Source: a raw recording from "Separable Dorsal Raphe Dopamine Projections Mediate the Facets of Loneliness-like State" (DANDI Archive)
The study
The authors ask how dorsal raphe dopamine input and social isolation affect the way central amygdala neurons represent social and non-social stimuli. Freely moving DAT-Cre mice, with ChrimsonR (red-light-gated channel) or tdTomato (control) in dorsal raphe dopamine neurons, explore a three-chamber arena for 5 min, then for 10 min with an unfamiliar juvenile mouse under one cup and a new object under another.

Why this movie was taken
It is one of many sessions, group-housed with or without red light, or after 24 h isolation. Here: male C407, dominant rank, ChrimsonR, isolated 24 h, red light off. Central amygdala neurons express GCaMP7f (brighter when active), imaged by one-photon miniature microscope through a GRIN lens. Left: spatially filtered fluorescence. Right: same field minus each pixel's 25th percentile in this clip. An outer ring is the lens rim and can flicker with motion; the filter leaves dark halos round active cells. The authors band-pass filtered and motion-corrected the movie. The clip is 59.7 s (200 frames, each averaging 6 raw frames, about 0.3 s), starting 8.8 min into a 16 min recording, by protocol with juvenile and object present. Approach times and scale are not given. It was not chosen for its content and may be uneventful.

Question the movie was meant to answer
Which neurons, if any, change in brightness during this minute, when and where?

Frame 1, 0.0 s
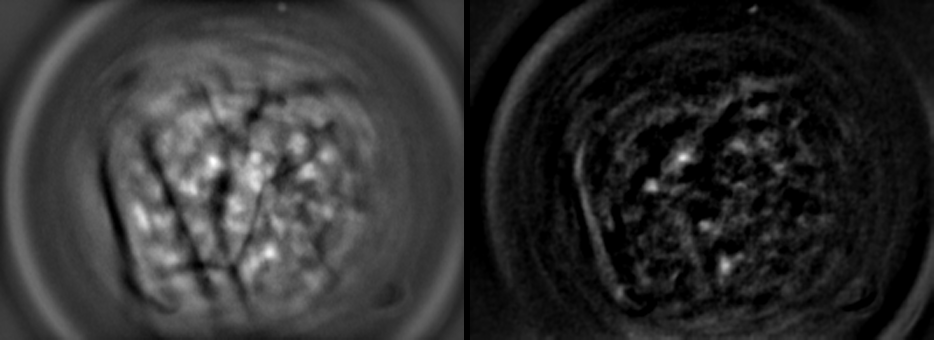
The central amygdala is a mostly GABAergic nucleus whose neurons inhibit one another and project to regions that shape arousal, defence and motivation. When one of these neurons fires, calcium enters through voltage-gated channels and GCaMP7f brightens, then fades over roughly a second or less as calcium is cleared, so bursts outlast the spikes that cause them. Dorsal raphe dopamine neurons innervate this nucleus, where in slices they also release glutamate onto most cells (PMC4752823), and they become more active on social contact after isolation. With the red light off, ChrimsonR is not deliberately driven, so input from them here is probably the mouse's own, though blue imaging light can itself depolarise ChrimsonR cells (PMC6066578).

The network is already sparsely active. Blood vessels, dark because haemoglobin absorbs light, divide a mottled bed of cell bodies and out-of-focus neuropil. Four compact, soma-like spots stand above their own low level: one between the long oblique vessel and the short central vessel, one closer to the oblique vessel, one near the thin branching vessel, and one beyond the lower vessel junction. They are probably neurons firing now or recently, but one frame cannot show whether they are rising or decaying. The bright line along the outermost vessel is probably residual tissue motion.

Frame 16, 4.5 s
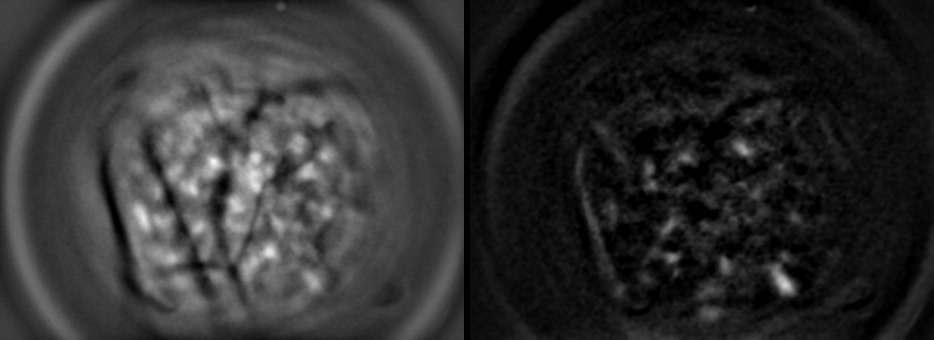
Activity passes from one small set of neurons to another, while most of the field stays near its low level. The neuron between the oblique and short central vessels holds until about 1.5 s and then dims, and the one near the thin branching vessel fades too, so both were ending a bout of firing. The neuron beyond the lower junction declines more slowly. A neuron near the upper end of the thin branching vessel brightens from 0.6 s, peaks around 2.4-3 s and begins to ease.

The strongest recruit, far beyond the lower junction near the tissue edge, appears at 1.5 s and is still climbing at 4.5 s. GCaMP7f rises within a fraction of a second, so this ramp probably reflects repeated or accelerating spiking. From 2.4 s, weaker signals appear near the lower junction and beside the oblique-vessel neuron. Mutual inhibition could drive such turnover, but so could separate inputs.

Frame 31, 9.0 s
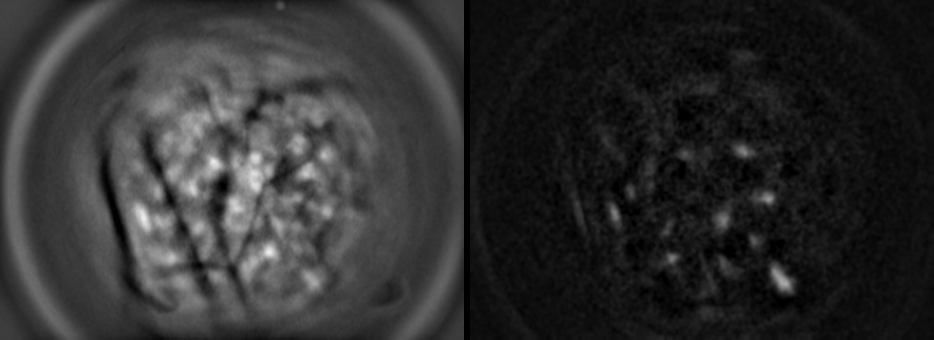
Recruitment continues one neuron at a time, alongside a few cells that keep firing. The neuron near the tissue edge stops climbing around 5.4-6 s and has lost about a third of its rise by 9 s. GCaMP7f would fade within a second or so of silence, so this slow decline probably reflects tapering spiking. The neuron near the upper end of the thin branching vessel is also still lit, so its earlier easing was not the end of its bout.

Between these two, a neuron nearer the edge cell appears by 5.4 s, peaks near 6 s and fades slowly. A second is faint at 6.6 s, clear by 7.5 s and still bright at 9 s. A third, beside the lower thin branching vessel, rises from 8.4 s. An elongated signal between the outermost and oblique vessels also strengthens by 9 s, but it rises as the outermost vessel shifts, so motion contributes.

The staggered onsets argue against one synchronous drive, and persistent cells alongside new ones mean recruitment need not silence its neighbours. The mottling and vessel outlines weaken together, probably as tissue motion subsides.

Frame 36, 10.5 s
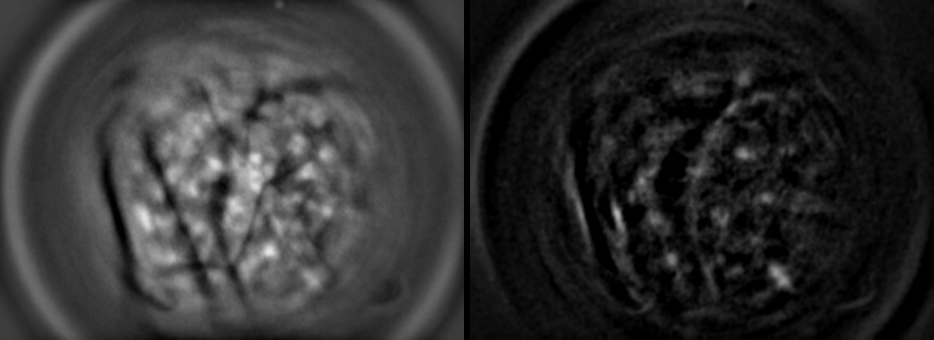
One more neuron joins the active set, beside the vessel that borders the upper tissue. It becomes distinct at 9.9 s, brightens by 10.2 s and remains visible at 10.5 s, a rise fast enough to fit a new burst of spikes. The neuron near the upper end of the thin branching vessel stays lit, and the edge neuron is still among the brightest though weaker at 10.5 s. The cell recruited around 7 s between those two fades from about 9.6 s, and the one beside the lower thin branching vessel dims from 10.2 s, so their firing has probably slowed.

At 10.5 s the tissue moves without sliding as a whole: its opposite sides draw slightly toward each other, as a change of focus or a deformation would produce. Vessel margins gain paired bright and dark edges and the lens rim flickers, so the broad bands are not a burst of network activity. The elongated signal between the outermost and oblique vessels waxes and wanes with the vessel edge, so the strengthening I noted there may be partly motion.

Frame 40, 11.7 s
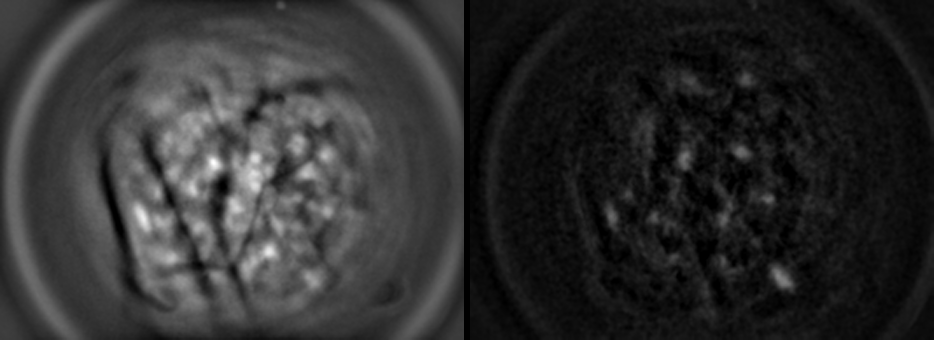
As the tissue settles, the sparse active set shows through again, and one neuron probably starts a new burst. A compact, soma-sized signal at the upper end of the short central vessel is absent through 11.4 s and clear at 11.7 s. GCaMP7f can rise that fast, but a single frame during residual movement leaves this provisional. It may be the cell that was active there at the start.

The edge neuron, the one near the upper end of the thin branching vessel and the one beside the upper vessel all stay lit through the movement, so these three are probably still spiking. A cell near the lower oblique vessel fades by 11.7 s.

The signal between the outermost and oblique vessels weakens but becomes rounder and remains after the vessel-edge line has nearly gone. That favours a real neuron there, with motion having exaggerated its earlier brightness.

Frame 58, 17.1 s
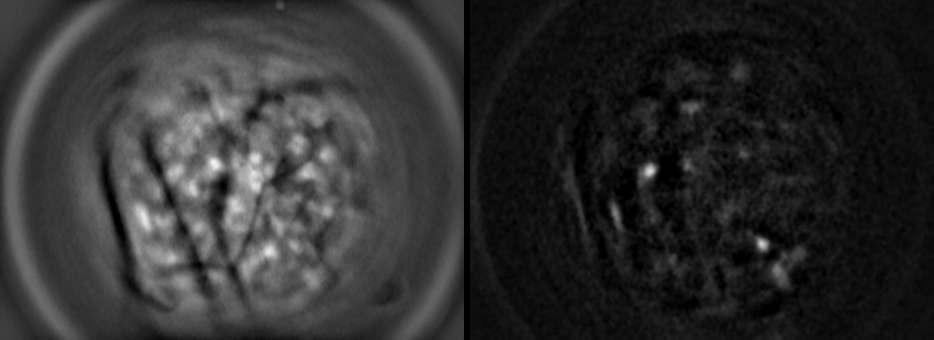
Firing shifts to two strongly active neurons as older bouts wind down. A neuron just inside the oblique vessel, faint at 13.5 s, is clear by 14.4 s, and climbs to about 16.2 s. It is the cell that was weakly active beside the oblique-vessel neuron from about 2 s. A second, between the lower junction and the edge neuron, emerges by 14.4 s, is strongest around 15.3-16.2 s, then eases. Signals this sustained probably reflect repeated spiking. Their near-coincident starts could reflect a shared input, though one pairing could be chance and the oblique-vessel cell's earlier bout had no such partner. A weaker neuron below the upper vessel follows, clear at 16.2 s.

The provisional cell at the short central vessel was a real burst: it peaks near 12.6 s, then fades to a weak signal. The neuron near the upper end of the thin branching vessel has almost faded by 17.1 s. The edge neuron also dims, so its long bout is weakening, while a fainter signal develops beside it.

The signal between the outermost and oblique vessels narrows again whenever the vessel edge brightens, so motion still contaminates it.

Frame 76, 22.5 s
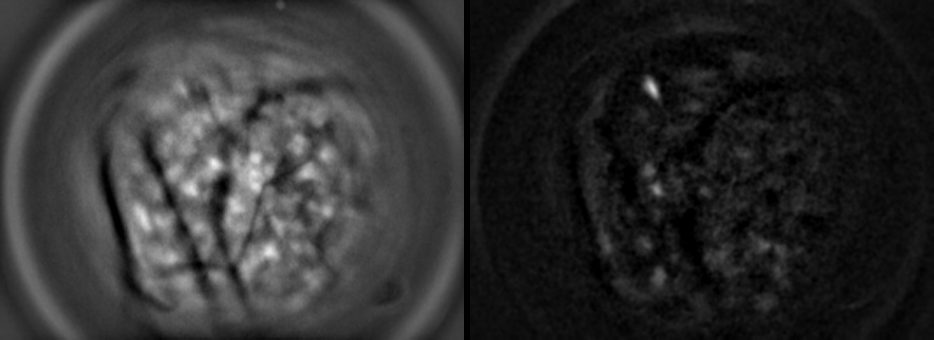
Firing moves to a new neuron in the upper tissue, beyond the upper end of the oblique vessel, as the previous pair winds down. The new neuron is faint at 18.9 s, climbs to about 21.6 s and is still the brightest cell at 22.5 s, a ramp that probably reflects sustained or accelerating spiking. It stays put while the surrounding vessel edges turn from bright to dark, so tissue motion does not explain it. A weaker neuron below the cross-vessel, toward the outermost vessel, is visible by 18.0 s, peaks near 19.5 s and has lost about 40% of its rise by 22.5 s.

The oblique-vessel neuron and its distant partner fade together over about 5 s, slower than GCaMP7f clearance alone, so spiking probably tapered off. Their matching rise and fall modestly strengthens the case for a shared input. The edge neuron keeps declining too. A cell touching the oblique-vessel neuron appears by 21.6 s and outshines it at 22.5 s, though movement makes this provisional.

The narrow signal between the outermost and oblique vessels disappears as the vessel edges shift, further weakening its case as a neuron.

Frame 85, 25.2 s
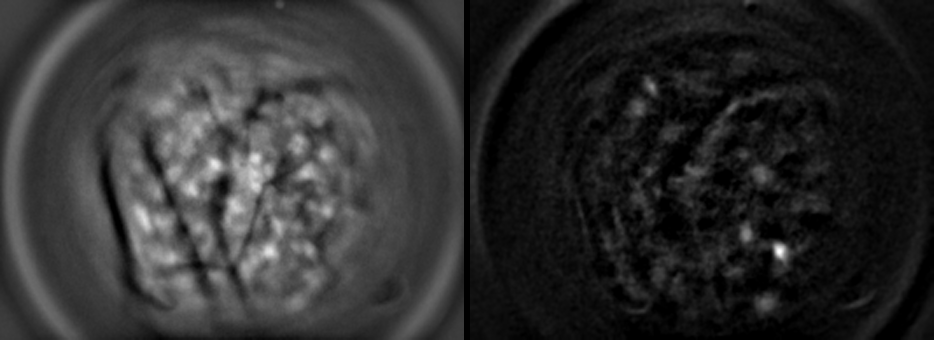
Firing moves back to the tissue beyond the lower junction as the upper neuron's bout ends. One neuron there, faint until 22.8 s, is distinct by 23.4 s and climbs to become the brightest cell from 24.0 s, probably through repeated spiking. It lies about three cell diameters from the earlier edge neuron, so it is a different cell. A second neuron beside it, toward the junction, follows about a second and a half later, clear by 24.6 s. The staggered onsets fit separate inputs or different thresholds for a shared one. A softer, slower signal also builds nearer the lower tissue margin from about 23 s.

The upper neuron declines steadily, while a signal next to it develops from about 24 s and is compact at 25.2 s. Another, beyond the upper thin branching vessel, strengthens by 25.2 s; it sits more than two cell diameters from the cell active near that vessel earlier, so it too is a new recruit.

The touching pair by the oblique vessel stays fixed while fading, supporting two real neurons. The curved band along the upper vessel brightens along with rim flicker, so it is probably motion.

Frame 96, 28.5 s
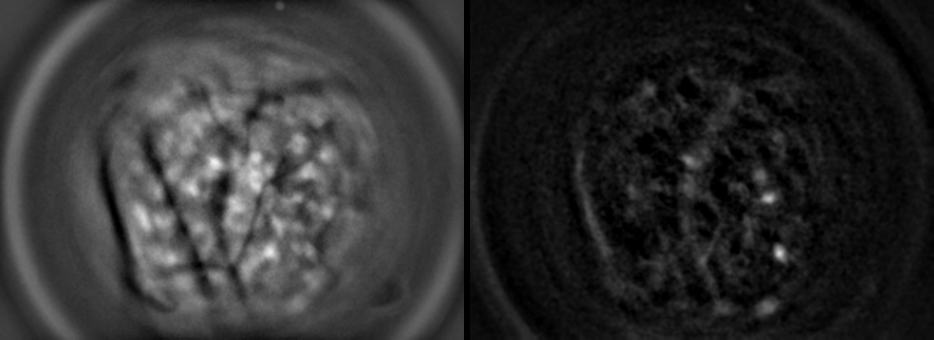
Firing narrows to the tissue beyond the lower junction and thin branching vessel, where one neuron starts as others wind down. The recruit lies just below the neuron that brightened beyond the upper thin branching vessel by 25.2 s. It is barely visible at 27.3 s, distinct by 27.9 s and brighter at 28.5 s, a rise that fits a fresh burst. It sits exactly where a neuron was active from about 7 to 15 s, so this is probably the same cell firing again. Its neighbour peaks around 26.4 s and dims but is still lit as the recruit climbs. Inhibition between them could produce this overlapping handover, but so could separate inputs; in its earlier bout the recruit fired without that neighbour.

The brightest neuron eases only slowly over 3 s, so it is probably still spiking, as is a steady cell nearer the lower tissue margin. The junction-side partner fades to about a third of its peak, so the two did not share a common end. The upper-tissue pair also nears its low level by 28.5 s.

A diffuse band beside the central vessel probably reflects movement or a focus or blood-volume change, so the compact spot at that vessel's upper end is only provisionally a new burst.

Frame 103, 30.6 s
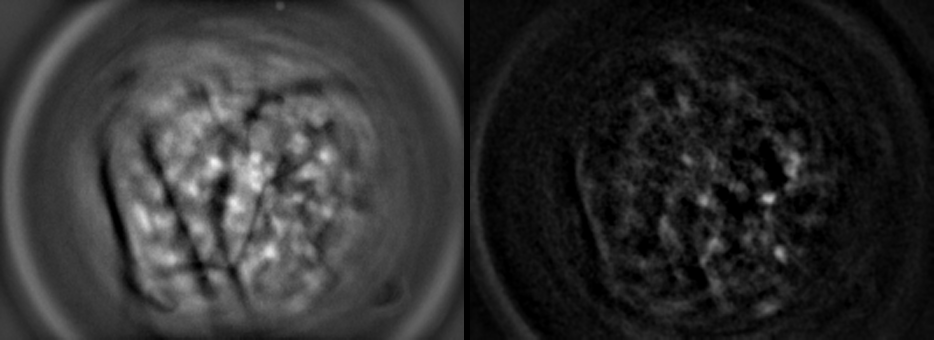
The neuron recruited beyond the thin branching vessel now dominates. It brightens to about 29.4 s, then loses only about a fifth of its rise by 30.6 s, longer than GCaMP7f would stay bright after one brief burst, so it is probably still spiking. Its upper neighbour falls to about a third of its peak, largely finishing the handover, while the formerly brightest neuron lower down and the cell at the lower tissue margin both decline gradually, as if their firing is tapering. These different time courses argue against a common drive for the group. Between the two brightest cells, a weak soma-sized signal appears around 29.4-30.0 s and subsides, perhaps a few spikes.

The spot at the central vessel's upper end spreads and fades with its diffuse surroundings, weakening the case for a new burst. From 30.0 s, dark gaps open near the branching vessel, with a bright patch growing beside them toward the tissue edge. Mottling rises across the field by 30.6 s, so movement or focus change probably contributes, and both this patch and a new spot by the branching vessel remain provisional.

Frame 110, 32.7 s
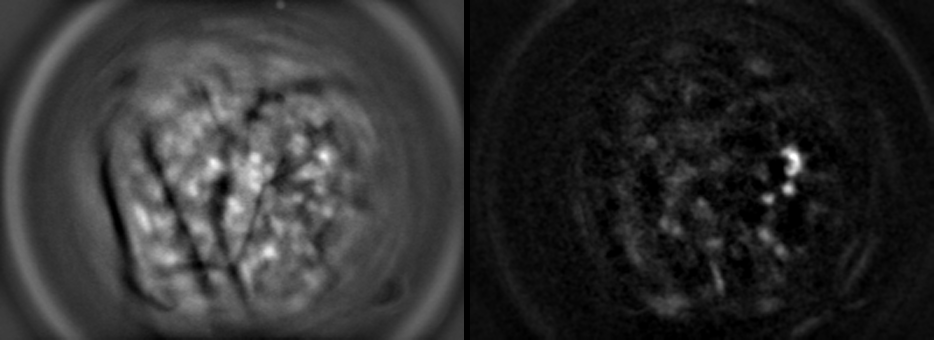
Firing now concentrates in a cluster at the tissue edge, above the previously dominant neuron. The patch I called provisional brightens steadily from 30.6 s to about 32.1 s and then holds, while the mottling across the field subsides, so it is real calcium activity and not movement. Its curved, two-lobed shape probably means two or more touching neurons, though one cell with a bright process is possible. The dark gap inside the curve fits the filter's halo. The ramp and plateau suggest repeated spiking.

A compact neuron just below the cluster appears by 30.9 s and is still strengthening at 32.7 s, outshining the earlier dominant neuron, which slowly fades. A weaker cell farther down becomes distinct by 31.8 s as its lower neighbour, the formerly brightest cell, declines. Adjacent cells rising together could reflect shared local input, but scattered light may link their signals. The spot by the branching vessel fades, so a burst there remains unproven.

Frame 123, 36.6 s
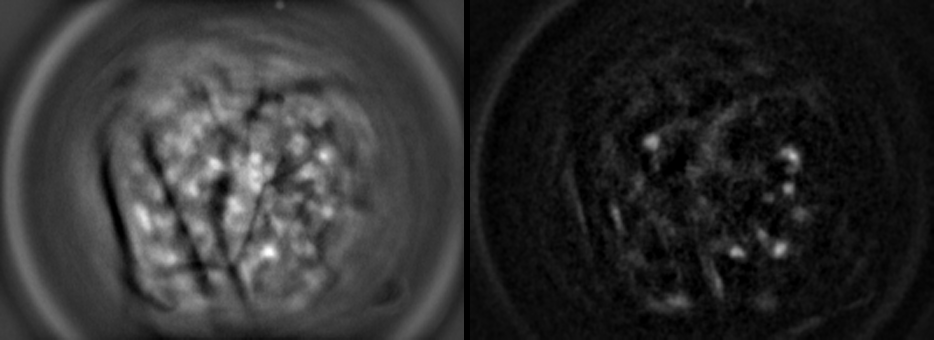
Firing leaves the tissue-edge cluster and spreads to separated neurons, including a pair beyond the lower junction. The formerly brightest cell there, which had been declining, rises again from about 33.9 s and keeps strengthening to 36.6 s. A cell on its junction side, faint at 33.9 s and clear by 34.8 s, climbs with it. The first is the same cell that fired around 24-25 s, but the second is not its partner from then, which lay more than a cell diameter away. Shared input to the new pair is possible, but this is not a repeat of one fixed pairing. The cell just above them fades, so the drive is selective.

Across the field, a neuron inside the oblique vessel's upper end builds from a faint signal to a bright, compact one by 35.4 s and holds, probably through repeated spiking. A weaker cell below the cluster appears by 34.8 s.

The cluster dims gradually, its lower lobe more than its upper, which favours separate touching neurons. The two cells beneath it also taper. The curved band along the upper vessel is probably motion again.

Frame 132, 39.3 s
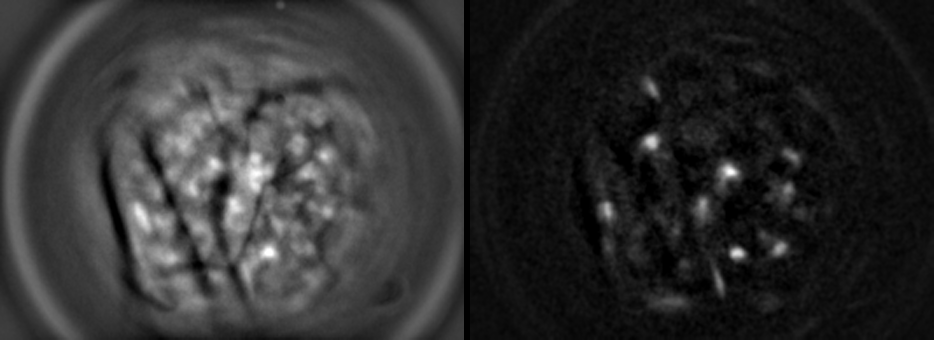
Firing shifts to the centre of the field, where a new neuron between the short central vessel and the upper thin branching vessel becomes the brightest cell. It is faint at 37.2 s, compact by 37.5 s and still climbing at 39.3 s, a ramp that probably reflects repeated or accelerating spiking. A weaker, elongated signal below it, beside the central vessel, emerges around 37.8 s and strengthens to 39.0 s; it may be a second neuron following about half a second later.

The neuron inside the upper oblique vessel resumes its climb, and so does the junction-side cell beyond the lower junction, so both are probably still spiking, perhaps faster. The junction-side cell's neighbour dims by 39.3 s, so any input they share does not fix how long each fires. The tissue-edge cluster continues to fade, its lower lobe to near its low level.

Signals also grow in the upper tissue and between the outermost and oblique vessels from 38.4 s, while vessel margins darken alongside. The upper-tissue one lies where a neuron fired strongly around 19-25 s, so it is probably that cell again; the other remains provisional.

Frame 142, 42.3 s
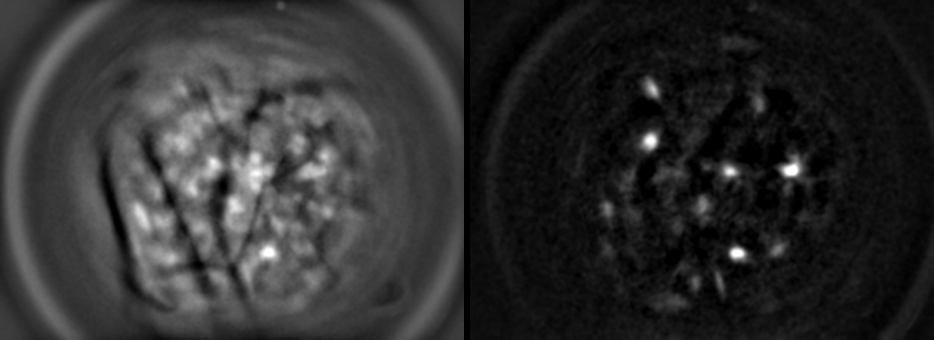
Firing moves back to the tissue edge, where one neuron of the earlier cluster becomes the brightest cell. It starts around 40.2 s beside the fading upper lobe, is clear by 40.8 s and climbs to 42.3 s, a ramp that probably reflects repeated or accelerating spiking. It sits where the cluster's lower lobe was, so it is probably that neuron firing again after falling almost silent by 39 s. The upper lobe does not brighten with it, so the drive is selective and the two lobes are separate cells.

The central neuron peaks around 39.9-40.8 s, then dims while the new cell climbs. Inhibition could contribute, but the upper oblique-vessel neuron stays bright and the junction-side cell is still climbing, so there is no general suppression. The junction-side cell's neighbour keeps fading, as does the elongated signal below the central neuron.

The upper-tissue signal peaks near 41 s without moving, as strong as the bout seen there earlier, which supports a repeat by the same neuron, whereas the one between the outermost and oblique vessels fades. A weak signal beneath the upper vessel appears by 41.4 s and eases, perhaps a few spikes.

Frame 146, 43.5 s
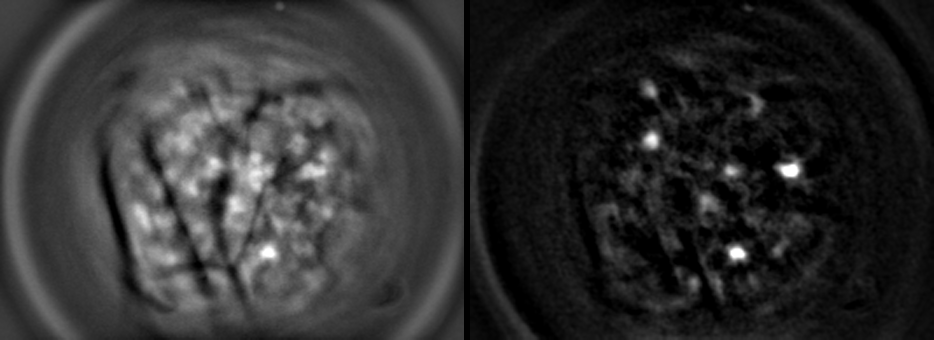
The active set stays broad, and the two strongest neurons are still climbing. The tissue-edge neuron gains about a fifth more by 43.5 s, and the junction-side cell beyond the lower junction also keeps rising, so both are probably spiking repeatedly; the change image is clipped at its brightest here, so their apparent plateaus are not real. The upper lobe beside the edge neuron keeps shrinking, while a pointed extension grows from the edge neuron toward the branching vessel, either a process or a touching cell. A faint neuron by the lower junction is also building slowly, though vessel margins nearby are shifting.

The central neuron and the junction-side cell's neighbour continue their slow decline, and the upper oblique-vessel neuron eases slightly, perhaps starting to taper. The upper-tissue signal fades while staying in place, as a neuron ending its bout would.

Vessel outlines darken and the mottling rises together, probably from movement or a focus shift. The weak signal beneath the upper vessel bends into a hook as this happens, so my suggestion of a few spikes there is now less secure.

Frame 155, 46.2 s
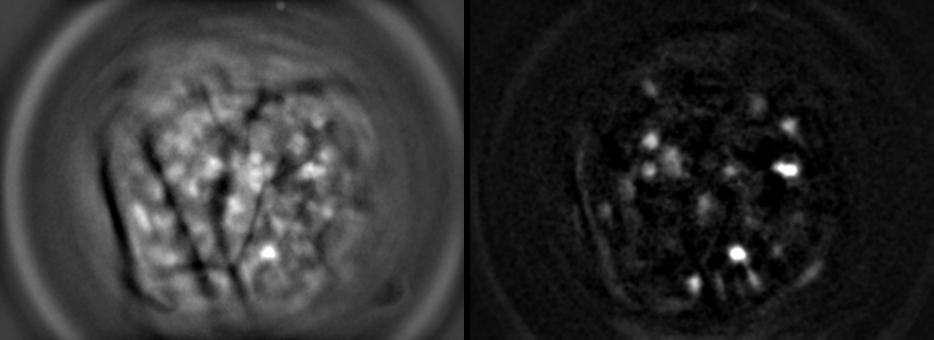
Firing recruits a few neurons in several places as the edge neuron passes its peak. Above the edge neuron, a cell is faint at 45.0 s and climbs to a compact signal by 46.2 s, a ramp that fits repeated spiking. Inside the oblique vessel, a small neuron just below the fading upper oblique-vessel cell emerges by 45.0 s and strengthens; it is the oblique-vessel neuron that fired around 14-22 s, now without its distant partner. Beside it lies a broader, dimmer signal that may be a deeper, out-of-focus cell or neuropil. This overlapping handover fits inhibition or separate inputs. The tissue settles around 45.0 s, so exact starts are uncertain.

The edge neuron peaks near 44.4 s and has lost about a fifth by 46.2 s, while its flank toward the branching vessel keeps brightening, so the flank is probably a touching cell. The junction-side cell reaches its peak around 45-46 s, and an elongated signal just below it strengthens. The central neuron fades further. A neuron by the lower junction strengthens by 46.2 s, though vessel margins nearby shift, so it is provisional. The hook beneath the upper vessel becomes a weak, rounded spot, partly restoring the case for a neuron.

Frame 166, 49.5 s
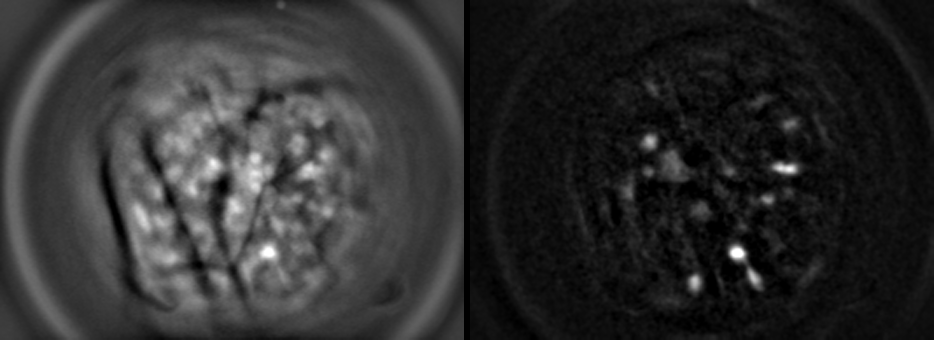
Firing shifts toward the lower tissue margin as the edge neuron's bout winds down. Just below the junction-side cell, the elongated signal, already distinct at 46.2 s, climbs to its brightest by about 49.5 s. It could be a process of that cell, but it keeps growing while the cell body declines from its peak near 45.6 s, which favours a second, touching neuron. The neuron by the lower junction stays compact as nearby vessel streaks fade, so I no longer regard it as provisional; its slow decline from 46 s suggests continued, tapering spiking.

The edge neuron dims gradually while its flank toward the branching vessel loses less, further evidence for two cells. Beneath them, a small neuron appears around 48.9 s and brightens by 49.5 s, probably a fresh burst. It lies where neurons fired around 7-15 s and again at 28-33 s, so this is probably the same cell's third bout.

The cell above the edge neuron and the small one inside the oblique vessel both fade, so their bouts were brief. The broad signal beside the latter persists, so the two are not driven together.

